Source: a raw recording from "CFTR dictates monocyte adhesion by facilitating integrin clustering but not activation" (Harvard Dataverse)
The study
The authors ask whether and how CFTR, the chloride channel mutated in cystic fibrosis, affects monocyte adhesion and the integrins involved. Flow-chamber movies were made on three days, with or without the chemokine CCL2 and with 0, 10 or 50 µM CFTR inhibitor.

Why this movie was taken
It is one of several fields with CCL2 and no inhibitor, for comparison with the other conditions. The monocytes' source is not recorded for this assay (other folders of the study use human blood monocytes). The sheets label the run '5P10I10CCL2'; the paper describes a P-selectin and ICAM-1 coating. Transmitted light with DIC-like relief; no fluorescent marker, so integrins cannot be seen. Dark bands at top and bottom appear to be the channel walls. Flow runs right to left (inferred from motion); shear stress and time since flow began are unknown. 30 raw frames, 0.1 s apart, 0 to 2.9 s (rate inferred); 512 x 512 px, about 0.97 µm per pixel (inferred). No addition during the movie is recorded. Fixed contrast, no registration. 'Adherence' names the assay, not each cell's behaviour. Cell density differs between fields, and 2.9 s is too short to judge long-lasting attachment.

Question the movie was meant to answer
With CCL2 and no inhibitor, which monocytes stay in place and which move under flow, and how?

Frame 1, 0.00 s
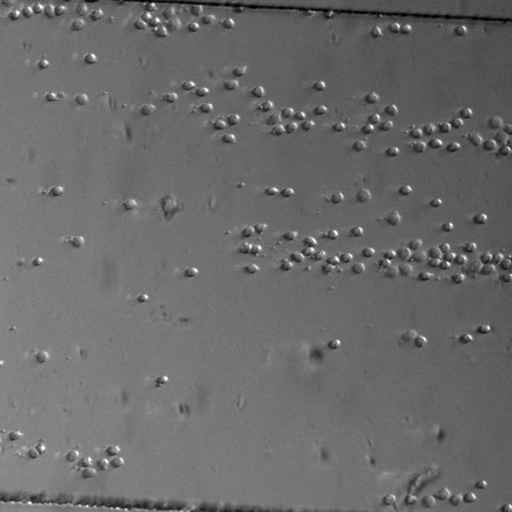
Monocytes on the floor of this flow chamber face a simplified version of an inflamed vessel wall, with P-selectin and ICAM-1 as the reported coating. In other leukocyte flow systems, PSGL-1 on the cell binds P-selectin through short-lived bonds that let cells tether and roll. Chemokine signalling, here CCL2 presumably through CCR2, then shifts integrins such as LFA-1 and Mac-1 toward high affinity, so they grip ICAM-1 and arrest the cell against drag. Whether CFTR supports that step is the study's question; this uninhibited field supplies the reference behaviour.

Well over a hundred cells already lie at the surface, most round, sharply focused and about 10–12 µm across. A minority, especially in the crowded central band, are broader and flatter, which suggests spreading after firm attachment, though a different cell type or a dying cell could look similar. The cells line up in bands along the flow axis, perhaps because captured cells help catch others or because delivery or coating is uneven. Small particles or protrusions lie on the downstream side of several cells; their nature is unclear. Blurred bodies are probably cells or debris above the focal plane. One frame cannot separate arrested from rolling cells; displacement in later frames must do that.

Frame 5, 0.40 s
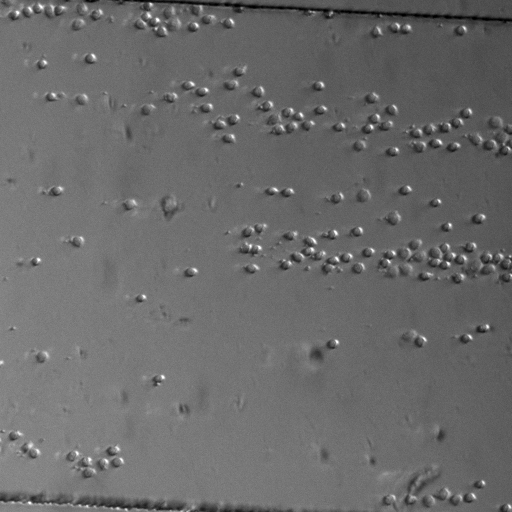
Most cells hold their places while a minority creep downstream, so firm and reversible adhesion coexist here. Nearly all cells in the crowded bands, including the broad, flat ones, keep position against flow. This is what integrin arrest on ICAM-1 would produce, though 0.4 s cannot exclude a long pause between rolling steps.

Several round, mostly isolated cells shift about 1–2 µm, only a few µm/s. The cell carrying a small appendage in the open lower area moves about 3 µm, and the appendage changes position on it, consistent with rotation. Such slow travel suggests rolling, with P-selectin–PSGL-1 bonds probably forming in front as rear bonds break.

Near the lower wall, one cell of a touching pair stays put for the first 0.1 s, then blurs beside its neighbour and refocuses on the downstream side, having moved about 13 µm. It probably lost surface bonds, passed partly over the neighbour and was recaptured there. The neighbour barely moves, and a particle is left behind.

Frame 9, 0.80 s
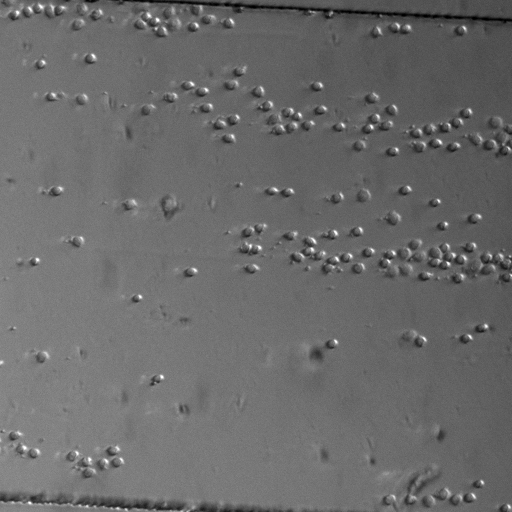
Adhesion fails completely for one monocyte here, while others keep rolling. Near the downstream end of the central band, a round cell slides about 3 µm between 0.4 and 0.7 s, slightly faster at each step, and is gone at 0.8 s. A faint streak in that frame runs over 200 µm downstream from its place, so drag probably broke its last bonds and swept it away. It had crept under 1 µm by 0.4 s, so brief stillness is no proof of firm integrin arrest, even within a crowded band. In the same frame, a cell squeezed between the upper wall and a cluster blurs, so it is probably lifting off too.

Two cells upstream, above the central band, and one in the open area below it each travel about 4 µm, near 10 µm/s and faster than the earlier creep. In the first two, most of the movement comes late, as expected if selectin bonds break irregularly. A free cell passes as a streak at about 2 mm/s, some 200 times faster, so the rollers must be held back by bonds. The appendage swings around its cell, supporting rotation. Near the lower wall, the cell that hopped earlier moves another 5 µm from its neighbour, so its recapture was reversible.

Most cells, including the broad ones, stay put, consistent with but not proving integrin arrest.

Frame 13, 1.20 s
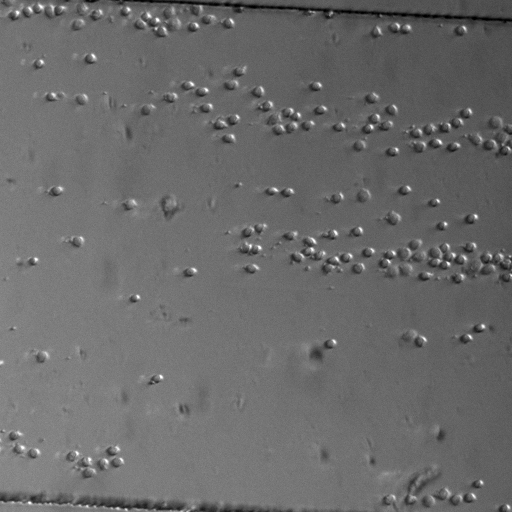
Recapture joins rolling in this interval. The monocyte that blurred beside the upper wall at 0.8 s comes back into focus by 1.1 s about 20 µm downstream of where it had been held, just beyond the cluster it was squeezed against, and then moves less than 1 µm by 1.2 s. The place it left is empty while the rest of the cluster holds, so this is a bound cell that let go, travelled a short way close to the surface and was caught again, rather than a new arrival from the stream. P-selectin could have re-tethered it, and contact with the cluster could have slowed it first. Whether it will hold cannot be told yet.

Rolling continues in small, fairly even steps. One cell above the central band and one in the open area below each move about 2–3 µm, roughly 5–8 µm/s, while several isolated cells creep only 1–2 µm. The appendage again changes position on its slowly moving cell. Steady slow travel suggests that new bonds are forming about as fast as rear ones break, without enough activated integrin to stop the cell.

The crowded bands and broad cells otherwise hold, and no cell is lost to the stream. Their continued stillness favours arrest, but remains brief.

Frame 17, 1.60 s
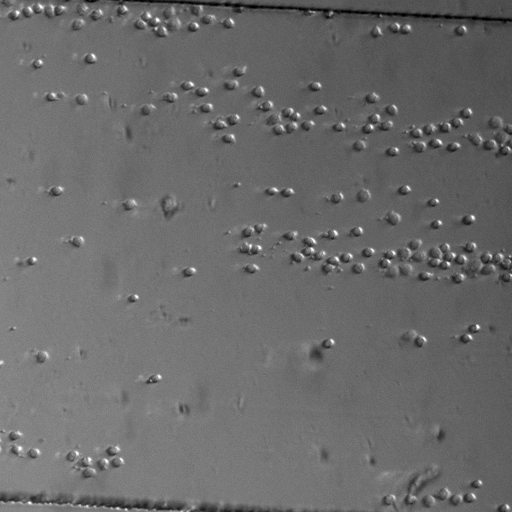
Rolling proceeds in two ways among neighbouring monocytes here: smooth creep and stick-slip. Just above the central band, one round cell moves only about 1 µm until 1.4 s, jumps nearly 4 µm within the next 0.1 s, then slows to under 1 µm per step. Drag probably broke its rear bonds, and the cell pivoted or rolled forward until new bonds caught it; in neutrophils on P-selectin, the break of a single rear tether causes just such a forward microjump (PMC4928115). The cell just upstream covers 3 µm in small, even steps, so local flow alone is unlikely to explain the jump. Chance bond breakage is more likely, though selectin and integrin contributions cannot be separated.

Below the central band, one cell rolls about 5 µm in uneven steps, averaging 12 µm/s, toward a neighbour just downstream that holds. The two probably feel similar flow, so their difference may lie in adhesion. The recaptured cell beside the upper wall still advances about 3 µm, so it has not arrested. The cell with the appendage advances about 2 µm as the appendage shifts forward, again consistent with rotation.

Nearly all crowded and broad cells stay put, with no clear capture or loss; their 1.6 s of stillness still cannot exclude a long pause.

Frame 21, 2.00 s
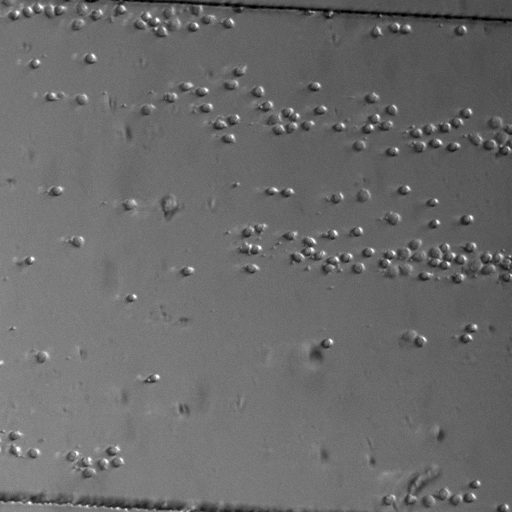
Rolling carries on at a low, fairly even pace, and no monocyte is clearly captured or lost. Below the central band, the cell approaching its holding neighbour advances another 2–3 µm (about 6 µm/s, half its previous speed) and is still just upstream of it. Its bonds are therefore not failing outright: new ones are probably forming often enough to brake it without stopping it. The recaptured cell beside the upper wall slows too, covering less than 2 µm.

Several isolated cells downstream and in the open areas, including the one with the appendage, creep only about 2 µm. In neutrophils on selectin plus ICAM-1, LFA-1 binding to ICAM-1 slows rolling before arrest (PMC9025114); something similar could act here, but dense selectin bonds or weak flow would also give slow travel.

Nearly all crowded and broad cells keep their places through 2.0 s. Integrin arrest remains the favoured explanation, although neighbours may also shield them from drag, so the contrast with isolated cells need not reflect integrin state alone.

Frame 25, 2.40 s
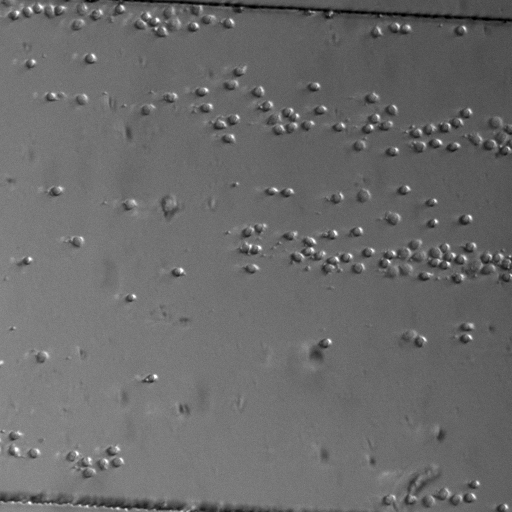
Bond failure now has two outcomes: one monocyte is lost to the stream, while another slips and is caught again. Near the downstream end of the band between the central band and the upper wall, a cell present at 2.0 s is gone by 2.1 s. A faint streak in that frame starts just downstream of its place and runs to the edge of the field, so it is very probably the cell being swept away. Its close neighbours hold, which favours failure of that cell's own bonds over a general surge in flow.

Downstream of the central band, an isolated cell jumps about 7 µm in the first 0.1 s, then creeps another 2–3 µm in shrinking steps. New bonds, selectin or integrin, evidently braked it. One cell near the upper wall rolls fairly evenly at about 10 µm/s. The roller beside its holding neighbour also averages about 10 µm/s, mostly in one late step that brings it almost level, so its earlier slowing was not progress toward arrest. The recaptured cell beside the upper wall moves less than 1 µm.

Most crowded and broad cells still hold, but this loss again shows that band position alone does not secure a cell.

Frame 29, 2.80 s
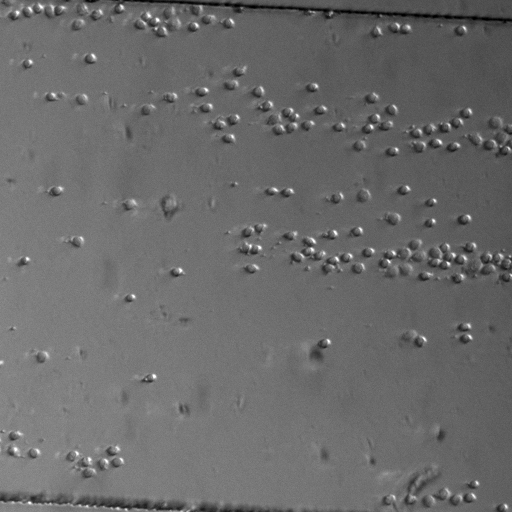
Adhesion settles back to holding and slow rolling, with no clear capture or loss. The cell that slipped downstream of the central band stays bound and advances only about 1 µm, so its new bonds have slowed it to a few µm/s without quite stopping it. The cell near the upper wall covers about 3 µm, slower than before.

The roller beside its holding neighbour moves only 2–3 µm, mostly early, and ends level with it, almost touching. Contact or shielding may now be slowing it, and since it has slowed and sped up before, this again need not mean arrest. Just above the central band, an isolated cell creeps about 2–3 µm in fairly even steps. Irregular bond turnover explains this mixture best.

Nearly all crowded and broad cells hold their places through 2.8 s. Under CCL2 without inhibitor, then, most monocytes here resist drag while a minority roll, slip or detach. Integrin arrest on ICAM-1 probably contributes to that majority, but persistent selectin bonds and shielding by neighbours remain possible. Any role for CFTR requires comparison with inhibited fields.

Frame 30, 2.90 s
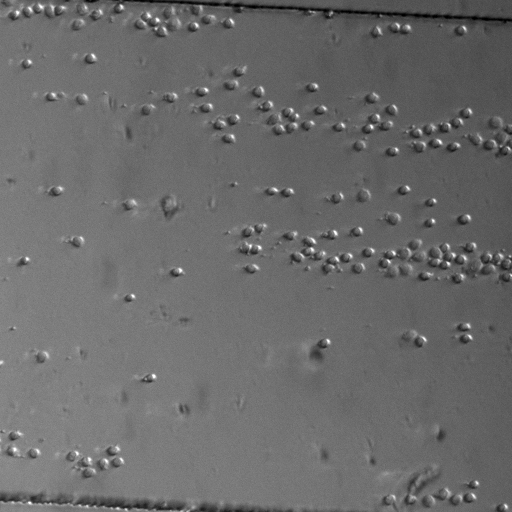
Adhesion changes very little in this last 0.1 s: I see no clear capture or loss, and nearly all crowded and broad cells remain in place. A few rollers still creep by up to about 1 µm, including the isolated cell near the upper wall and the cell that hopped near the lower wall; for the first, this fits its earlier pace. The cell with the appendage moves less, close to what a single step can resolve, and the appendage shows no clear turn.

Such small steps fit continued bond turnover, with no sign that these creeping cells have switched to integrin arrest. Across 2.9 s, then, most monocytes with CCL2 and no inhibitor hold, while a minority roll, slip or detach. Holding fits chemokine-activated integrins gripping ICAM-1, but CCL2's contribution needs the fields without it, just as CFTR's needs the inhibited ones.

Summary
Monocytes in this chamber balance drag against bonds to a coating reported as P-selectin and ICAM-1. In other leukocyte systems, short-lived selectin bonds allow rolling, and chemokine-activated integrins then arrest the cell. Here, well over a hundred cells are already bound at 0.00 s, and most, including nearly all the crowded and broad ones, hold through 2.90 s.

A minority of mostly isolated cells creep downstream, usually at 2–12 µm/s, while free cells streak past, one at about 2 mm/s. An appendage changing position on one roller supports rotation. Motion can be stick-slip: one cell jumps nearly 4 µm between 1.4 and 1.5 s, and another about 7 µm between 2.0 and 2.1 s before slowing again. Two cells let go and are recaptured: one near the lower wall, past its neighbour, by 0.4 s, and one beside the upper wall, about 20 µm downstream, between 0.7 and 1.1 s. Two others vanish from bands, by 0.8 and 2.1 s, each leaving a streak downstream. I see no cell newly captured from the stream. Bonds therefore form and fail throughout.

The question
The movie answers this largely. Comparing 0.00 with 2.90 s shows that most monocytes stay in place, especially in the bands. About 16 move 3 µm or more, mostly isolated cells; several roll 12–19 µm and the two recaptured cells travel nearly 30 µm. The intermediate frames show how: steady creep, stick-slip, hopping with recapture, and loss.

Position does not fully predict behaviour, since two band cells were lost and a roller drew level with a holding neighbour. Holding fits integrin arrest on ICAM-1, but shielding or long pauses could also contribute within 2.9 s. Other fields from the same day help: without CCL2, about 90% of tracked cells moved at least 3 µm in both fields checked, against 13–14% here and in a second CCL2 field. CCL2 therefore probably drives the holding. Two fields with 50 µM inhibitor disagreed (13% and 77% moving), so CFTR's role stays open.

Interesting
1. Two cells slow progressively. An isolated monocyte below and downstream of the central band covers about 5–6 µm by 0.80 s, 3–4 µm more by 1.60 s, 2 µm by 2.40 s and 1 µm by 2.90 s. The cell recaptured beside the upper wall covers about 3, 2, 0.7 and 0.5 µm in successive 0.4 s intervals from 1.20 s. They may be approaching integrin arrest. The slowing is clear but its cause is uncertain, because other rollers fluctuate. Longer movies with LFA-1 or Mac-1 blockade, alongside activation-reporting antibodies, would test this.

2. A particle much smaller than a monocyte, between the two main bands, creeps about 6–7 µm in small steps. It could be a platelet or cell fragment with selectin ligands. Motion is fairly certain, identity is not. CD41 and CD14 labelling, with P-selectin or PSGL-1 blockade, could distinguish these.

3. Release seems to announce itself. Both lost cells, the upper-wall cell that hopped and the cell that jumped 7 µm each slide about 1 µm or more in the last 0.1 s before letting go, after slower creep; the lower-wall cell does not. Bonds may fail one after another as load shifts to those remaining. With five events, confidence is low. Membrane dye and faster imaging would show whether rear tethers break in sequence.

